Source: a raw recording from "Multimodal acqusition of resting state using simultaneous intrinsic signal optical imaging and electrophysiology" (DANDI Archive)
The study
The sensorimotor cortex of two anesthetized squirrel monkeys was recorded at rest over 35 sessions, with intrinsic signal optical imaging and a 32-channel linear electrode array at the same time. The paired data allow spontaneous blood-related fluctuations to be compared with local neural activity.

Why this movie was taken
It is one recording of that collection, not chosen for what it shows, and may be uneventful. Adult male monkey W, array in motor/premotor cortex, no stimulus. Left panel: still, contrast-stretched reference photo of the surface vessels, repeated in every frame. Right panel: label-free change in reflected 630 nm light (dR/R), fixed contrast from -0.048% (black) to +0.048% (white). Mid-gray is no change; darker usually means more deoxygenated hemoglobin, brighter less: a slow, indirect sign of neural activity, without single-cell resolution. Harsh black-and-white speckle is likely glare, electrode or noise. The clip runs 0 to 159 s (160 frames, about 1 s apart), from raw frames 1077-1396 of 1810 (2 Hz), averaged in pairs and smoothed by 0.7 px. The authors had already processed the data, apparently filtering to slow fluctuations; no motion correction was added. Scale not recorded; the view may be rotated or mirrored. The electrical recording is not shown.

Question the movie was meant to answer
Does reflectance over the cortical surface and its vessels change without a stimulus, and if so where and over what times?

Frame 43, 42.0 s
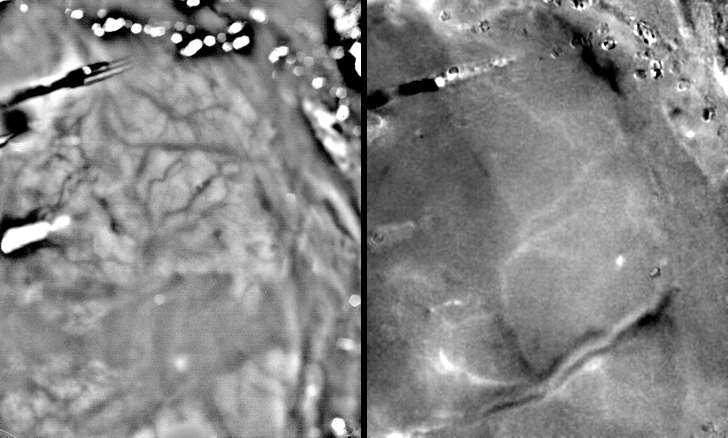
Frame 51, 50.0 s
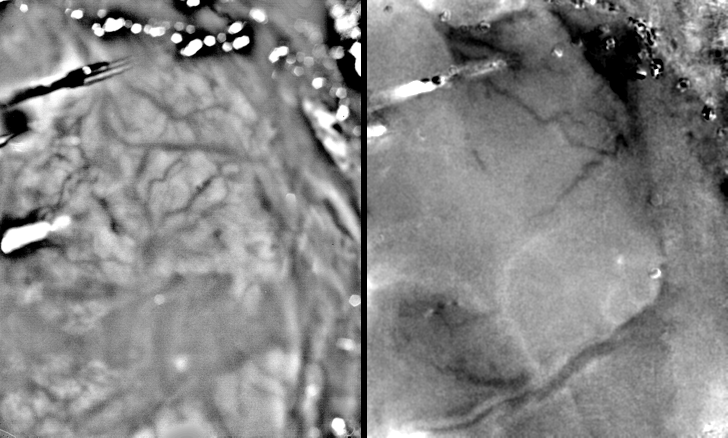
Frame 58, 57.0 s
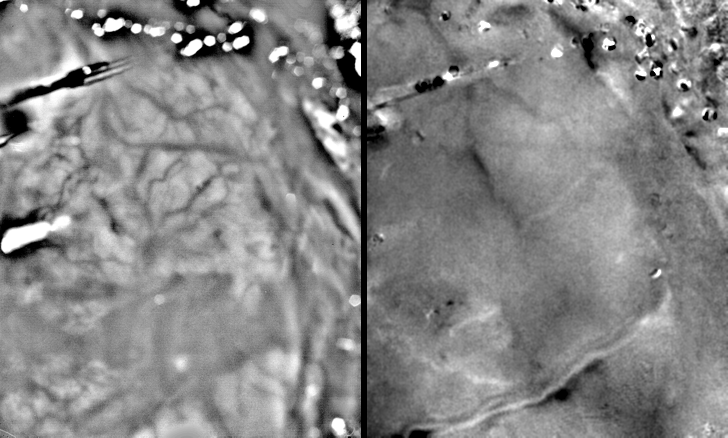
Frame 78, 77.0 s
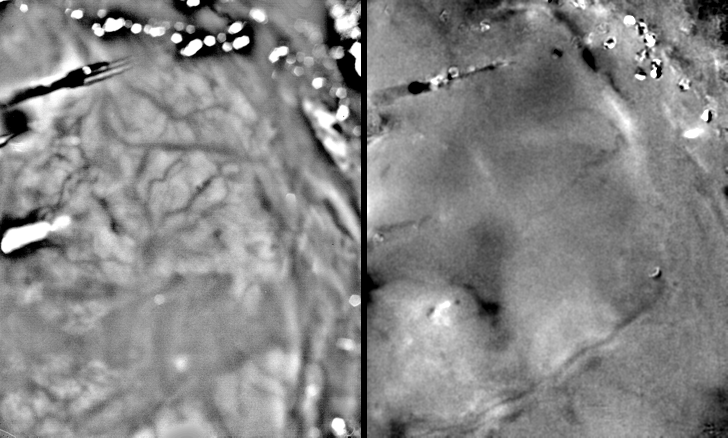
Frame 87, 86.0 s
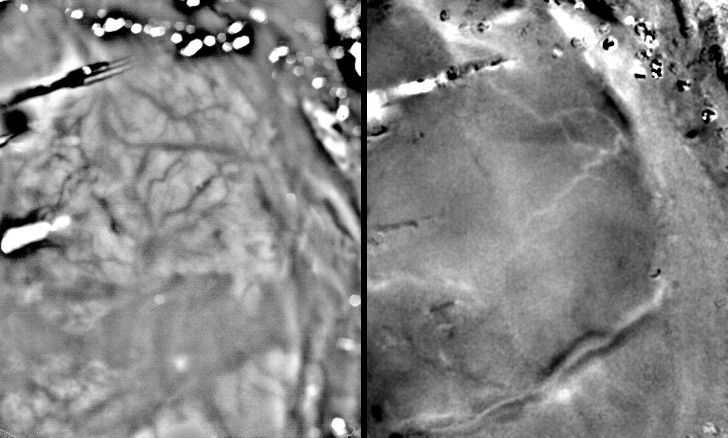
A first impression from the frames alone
Presumed veins mark the edges between independently changing tissue territories. Seen: at 42-45 and 131-136 s the dark shaft-side tissue ends along the border vessel. At 81 s a pale rounded bed ends at the trunk's course, and at 11-13 s a pale patch on the other side ended along that course. The edges stay while either side may be the dark one. Established knowledge: a surface vein often collects from tissue on both sides, so it need not divide them. Inference: the edges may be arterial supply watersheds with veins lying along them, which would give each vein mixed blood from two out-of-step beds. Alternatives are drainage domains, or a cytoarchitectonic or functional border.

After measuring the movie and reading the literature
Some patches of resting cortex end near vessels
In a resting anesthetized monkey, patches of cortex brighten and darken out of step, and in this recording two of their edges lie along surface vessels, but most vessel-and-recording pairs tested did not separate the tissue better than randomly placed lines.

What counts against the claim comes first. With one test applied to the same three vessels in four recordings of monkey W, 2 of 11 vessel-movie pairs separated tissue better than randomly placed lines at p<0.05; none survives correction. The tests that would show a cause, arterial angiography, motor mapping and the paired electrical signal, cannot be run here.

What is seen in this movie is sound. At 42-45 and 131-136 s the shaft side of the border vessel was dark and the far side pale, and at 13 s this was reversed. At 81 s the bed beside the trunk was pale and at 13 s darker than tissue across the trunk. Each side was the brighter in similar numbers of frames. Seed maps show separate patches. The border vessel is the better case here (r=-0.18; p=0.005 and 0.033 with two masks); the trunk is weaker (p=0.08 and 0.13), and correlation falls lower 30-40 px outside it. Edges are 10-17 px wide, not lines.

Across recordings the two exchange roles. The border edge is not on its vessel in any of the other three W movies. The trunk passes the strict test in 1 of 4 movies, and a narrower test in 3 of 3; in the fourth its correlation is ordinary and the drop lies 20-40 px away. The upper-right branch passes in 0 of 3. One vessel in monkey CS passes, but was picked after seeing the map.

Could the processing make this? Averaging two frames and 0.7 px smoothing cannot create broad patches (inference). The field mean is nearly flat, 2-4 grey levels against about 27 for single pixels, as if a shared signal had been removed. That can push patches into opposite phase, so 'independent' may be overstated; it does not choose edge positions, and the random lines share it. The 160 s excerpt holds few slow cycles, so chance alignments are easy.

I conclude that a mosaic of slow patches is shown, that vessels in general do not mark its edges, and that a stable seam at the trunk is possible but unproved. Watersheds, venous identity and mixed blood are untested or not shown; random tissue midpoints are better predicted by their neighbours than the vessel is. The nearest opened paper, PMC6099526, already reports localized slow oscillations related to individual vessels in human cortex. Longer recordings of the same trunk, with angiography and before any removal of a shared signal, would decide.

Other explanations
1) Patches whose edges shift between recordings and sometimes meet a vessel by chance (about 35%; the leading reading for the border vessel). FOR: the border edge is on its vessel only here and about 24 px or more away, or weak, elsewhere; main-movie off-vessel edges do not match 870 or 867 (p=0.33, 0.11); few slow cycles in 160 s. AGAINST: trunk bed seen again in 870 and 867.
2) Fixed functional or cytoarchitectonic border with the vessel incidental (about 20%). FOR: off-vessel edge maps agree modestly, 870 vs 864 r=0.31, p=0.037; 870 vs 867 r=0.23, p=0.025; both 870 and 864 edges near the border vessel are off it. AGAINST: main movie does not match.
3) Processing, masking or motion as the main cause (about 10%). FOR: flat field mean can create opposite signs; an opaque vein can hide a gradient and sharpen an edge. AGAINST: neither picks one vessel and spares another; motion gives thin bright/dark pairs, not broad beds (inference).
Mixed venous blood: not shown. Main trunk is predicted from its two sides with R2 0.72, random tissue midpoints 0.95, 870 trunk 0.16, 867 trunk 0.25.

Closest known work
Nearest: PMC6099526 (opened, passages). Human cortex during surgery shows localized regions of slow haemoglobin oscillation, each with its own frequency, that 'seem to relate to individual blood vessels'. Same: separate slow vascular patches tied to vessels. Differs: regions overlap, and the passages read do not put veins on the edges. What is left as new is only the candidate that one trunk lies on an edge in repeat recordings.
PMC12715225 (opened, passages): rat vasomotion aligned to middle cerebral artery territories, deoxyhaemoglobin more to draining veins. Differs: spreading wave, no vein-edged beds.
PMC11931294 (opened, passages): mouse draining veins during locomotion; no borders in the passages read.
PMC4922613 (not opened, abstract only): local plus global haemodynamic components in mouse cortex.
PMC3961585 (not available): content not checked.

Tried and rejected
Mixed-blood regression: not diagnostic, random tissue fits better. First off-vessel map mask left 0-9% of pixels and failed; repeated with a relative threshold. Correlation-drop maps across vessels are partly circular, so replaced by pairs straddling the vessel with random-placement controls. 'Clear in 2 of 3 other W movies' from a check was withdrawn as a significance claim, since the stricter test passed only 870. Automatic registration of 870 to 867 was weak (r=0.21), so 867 was hand-traced.

